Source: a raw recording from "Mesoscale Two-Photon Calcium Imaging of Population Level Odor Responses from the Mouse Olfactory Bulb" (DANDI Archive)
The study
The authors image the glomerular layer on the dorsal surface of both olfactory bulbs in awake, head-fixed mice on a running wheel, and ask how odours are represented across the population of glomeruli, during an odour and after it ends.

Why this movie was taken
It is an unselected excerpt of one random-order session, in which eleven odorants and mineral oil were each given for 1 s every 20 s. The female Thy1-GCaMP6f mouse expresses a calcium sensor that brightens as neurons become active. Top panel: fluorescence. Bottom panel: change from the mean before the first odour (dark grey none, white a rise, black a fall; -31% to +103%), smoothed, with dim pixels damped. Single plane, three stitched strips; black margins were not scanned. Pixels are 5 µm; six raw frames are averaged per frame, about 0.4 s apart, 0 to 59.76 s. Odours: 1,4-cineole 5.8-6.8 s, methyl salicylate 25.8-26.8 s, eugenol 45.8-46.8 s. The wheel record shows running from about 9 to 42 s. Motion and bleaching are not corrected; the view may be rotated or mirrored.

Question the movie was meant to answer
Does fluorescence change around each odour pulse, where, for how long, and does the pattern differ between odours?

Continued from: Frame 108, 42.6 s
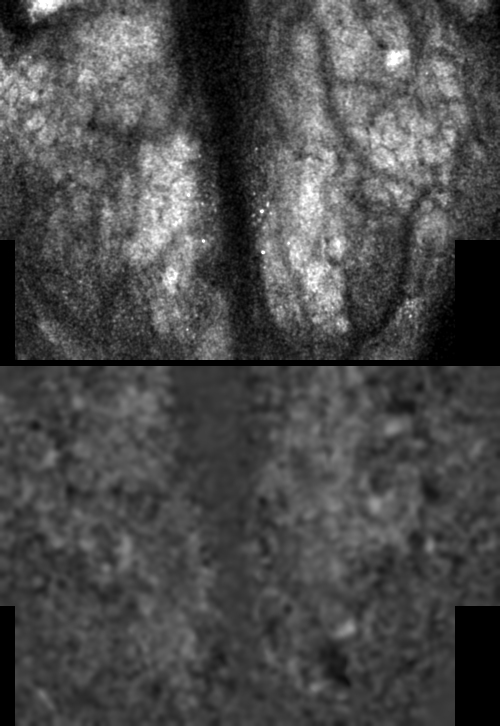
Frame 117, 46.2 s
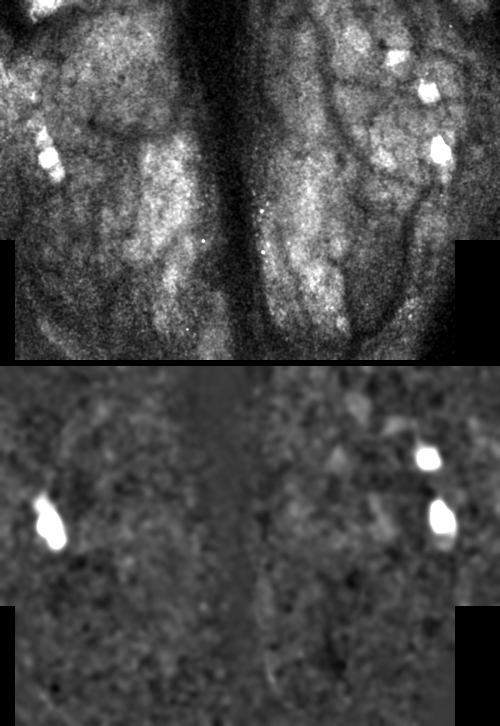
Mitral and tufted cells of a few outer lateral glomeruli in both bulbs respond powerfully to eugenol, 0.4 s after onset. Until 45.4 s both bulbs held only weak, shifting fluctuations, and the former cineole glomeruli were back near baseline. By 46.2 s two separate sites in one bulb and an elongated cluster in the other, resolving into about three beads in raw fluorescence, saturate the change map. Such speed suggests an early inhalation, and the selectivity suggests high-affinity receptor types with roughly mirrored glomeruli. In other work, eugenol receptors such as mOR-EG map to the dorsal bulb, but these sites cannot be assigned to one.

The odours share some glomeruli. One of the two strong sites is the lateral neighbour of the main cineole glomerulus, also recruited late by methyl salicylate, and one bead of the opposite cluster was among the early methyl salicylate sites. These glomeruli may receive broadly tuned receptors, or be unusually excitable.

Nearby patches rise only modestly, perhaps through weaker receptor input. Running stopped 4 s ago and the tissue is still, so movement is a poor explanation. The medial edges lack the beaded rises seen with methyl salicylate, which shows that those are odour-specific and fits receptor types that eugenol does not engage.

The dark patch noted at 42.6 s recurs without its compact partner, weakening the idea of local activity with paired inhibition.

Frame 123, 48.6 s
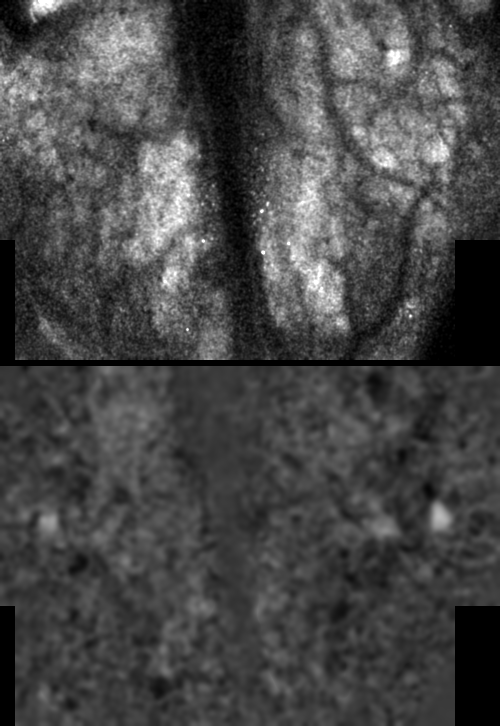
Mitral and tufted cells wind down much of the eugenol response in stages, leaving one glomerulus in each bulb active 1.8 s after the pulse. The strong sites hold through 46.6 s, when several weaker patches join, including beads at the outer margin that methyl salicylate had excited strongly. These probably have less eugenol-sensitive receptors, because they fade again by 47.4 s as the odour clears.

By 47.4 s one of the two strongest sites in the more broadly responding bulb has gone, while its neighbour persists, still at about double its resting fluorescence until 48.2 s. In the other bulb the cluster shrinks to its brightest bead, which falls to about 75% above baseline by 47.8 s, suggesting that the cluster contained several glomeruli. Both survivors then dip together at 48.6 s, to about 60% and 45%. A shared one-frame dip could be a pause between inhalations, so it need not mark the end of either response. Their mirrored positions and timing fit a shared receptor type, though this is a guess. Such persistence outlasts simple GCaMP6f clearance and suggests lingering input.

A dark area near the lost site from 47.4 s could be inhibition; the tissue does not move sideways, but a small focus change is equally plausible.

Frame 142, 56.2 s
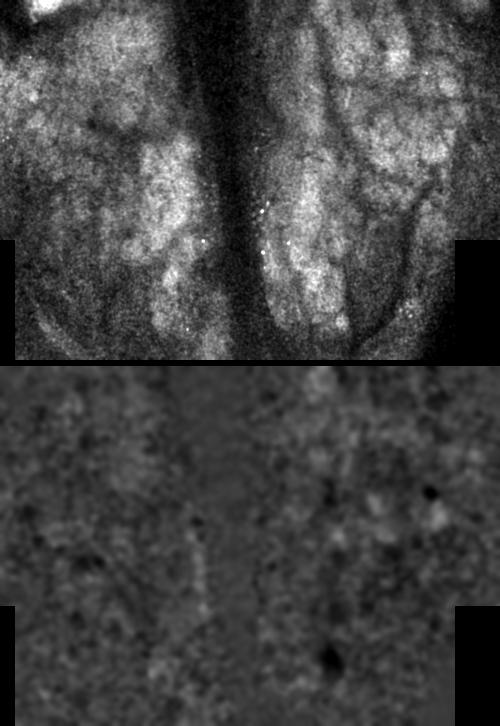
Mitral and tufted cells of one eugenol glomerulus stay strongly active for more than six seconds after the pulse, with a weaker counterpart in the other bulb. The survivor's drop at 48.6 s was a single-frame dip: it is back near double its resting fluorescence by 49.0 s, stays above 80% to 52.6 s, also in raw fluorescence, falls to about 55% at 53.8 s, and flickers between about 10 and 35% from 54.6 to 56.2 s. The counterpart recovers too, to about 70% at 49.4 s, then holds near 25-50% until 53.4 s before fading by 54.2 s.

GCaMP6f calcium clears far faster than this, so these neurons probably keep receiving input, such as traces of eugenol sniffed onto a high-affinity receptor type, or keep firing through slow adaptation or local excitation. The brief dip fits a missed or weak inhalation. Their shared dip, recovery and decline support the guess of a common receptor type in the two bulbs, though the counterpart's lower level would need weaker input, stronger inhibition or poorer focus there. This survivor outlasts methyl salicylate's hold-out and is not the same glomerulus.

The dark spot beside the glomerulus is sharp even when its activity is weak, arguing against paired inhibition. A thin line along the opposite bulb's medial edge suggests slight tissue or focus shift without running, but sideways movement is negligible.

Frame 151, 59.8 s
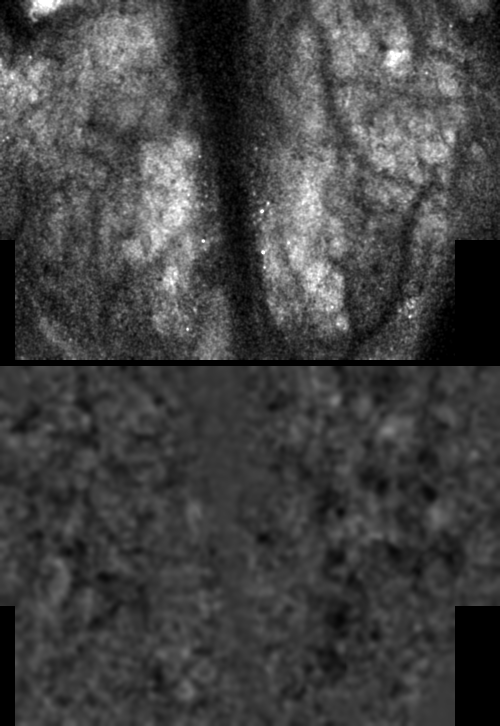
Mitral and tufted cells in both bulbs end the recording close to their pre-odour state, 13 s after eugenol ended, with no new burst. The last eugenol glomerulus keeps only a weak rise, which nearly vanishes at 58.2 s, returns to about 40% by 59.0 s and is faint again at 59.8 s. Weak sniff-driven input could do this. The dark spot beside it stays equally dark through these changes, so its neighbour's flicker is not mirrored by inhibition there. The separate dark patch farther along the same bulb varies modestly, and the tissue does not shift sideways, so a spontaneous fluctuation is as likely as a small focus change; either way, this late remnant is poor evidence for continuing odour drive.

Over the minute, methyl salicylate and eugenol recruited mostly different glomeruli in both bulbs, with a few shared, and each left a selected glomerulus active for several seconds. Cineole's late surges remain ambiguous: similar sites joined the odour-free burst at 20.7 s, stayed raised while the mouse ran and returned to baseline when it stopped.

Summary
Sensory neurons sharing a receptor converge on the same glomeruli, where they excite mitral and tufted cells; GCaMP6f mainly reports calcium in these output neurons. At rest (0-5.6 s) they only flickered. Cineole (5.8-6.8 s) was followed by patchy activity at 7.6 s and a surge across both bulbs at 8.0 s, just before running began. The strongest sites then stayed raised, on average by about 35-60%, for the whole run (9-42 s), fluctuated, joined a broad odour-free burst at 20.7 s, and returned to baseline by about 44 s, once the mouse had stopped. Methyl salicylate (25.8-26.8 s) recruited outer lateral and medial-edge glomeruli in both bulbs by 26.3 s and deeper lateral ones by 27.1 s. Most fell back by 28.7 s, but one stayed intense to 31.1 s and declined over the next few seconds. Eugenol (45.8-46.8 s), given at rest, strongly drove a few lateral glomeruli in both bulbs by 46.2 s; one stayed strong, apart from a single-frame dip, until about 53 s. By 59.8 s both bulbs were near their starting state.

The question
Partly answered. Methyl salicylate (26.3-27.1 s) and eugenol (46.2-46.6 s) each raise fluorescence within about half a second, in mostly different glomeruli of both bulbs; methyl salicylate also recruits the medial edges, which eugenol does not. The patterns overlap: one lateral glomerulus rose after all three odours. Most methyl salicylate and eugenol sites fade within about 2 s of the pulse ending, but one outlasts methyl salicylate by over 4 s and another outlasts eugenol by over 6 s. Cineole's own pattern and duration are unclear, because its main surge came late, just before running, and the same sites then followed the run. Sideways movement was small (at most about 6 µm, near 11 s, and under 2 µm change at the odour onsets), so it does not explain the compact responses; focus change was not measured. Each odour appears once, without a mineral oil trial here, so reliability and odour specificity remain untested in this mouse. In another mouse of the study, mineral oil evoked no comparable response.

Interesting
1. One methyl salicylate glomerulus stays intense while its late-recruited partner drops at 27.5 s, and a different glomerulus outlasts eugenol. High-affinity receptors sensing lingering odour, slow adaptation or local excitation could do this. I am fairly sure of the persistence, unsure of the cause. Measuring odour with a photoionisation detector, varying concentration and imaging sensory axons alongside output neurons would separate these.

2. The two eugenol survivors, one in each bulb, dip together at 48.6 s, recover by 49.4 s and end within about a second of each other, although one is weaker. They may share a receptor type and follow the same sniffs; I am moderately sure of the shared timing, less of the receptor. Repeated trials with sniff recording and receptor-tagged glomeruli would test this.

3. Lateral glomeruli and medial tissue stay raised for the whole run, with an odour-free burst at 20.7 s. Faster sniffing, arousal or a run-long focus change could cause the sustained level. Confidence that the burst is partly neural is moderate, because a similar one occurs in a mouse sitting still. Respiration and pupil recording, naris occlusion, runs without odour and a calcium-insensitive reference would help.

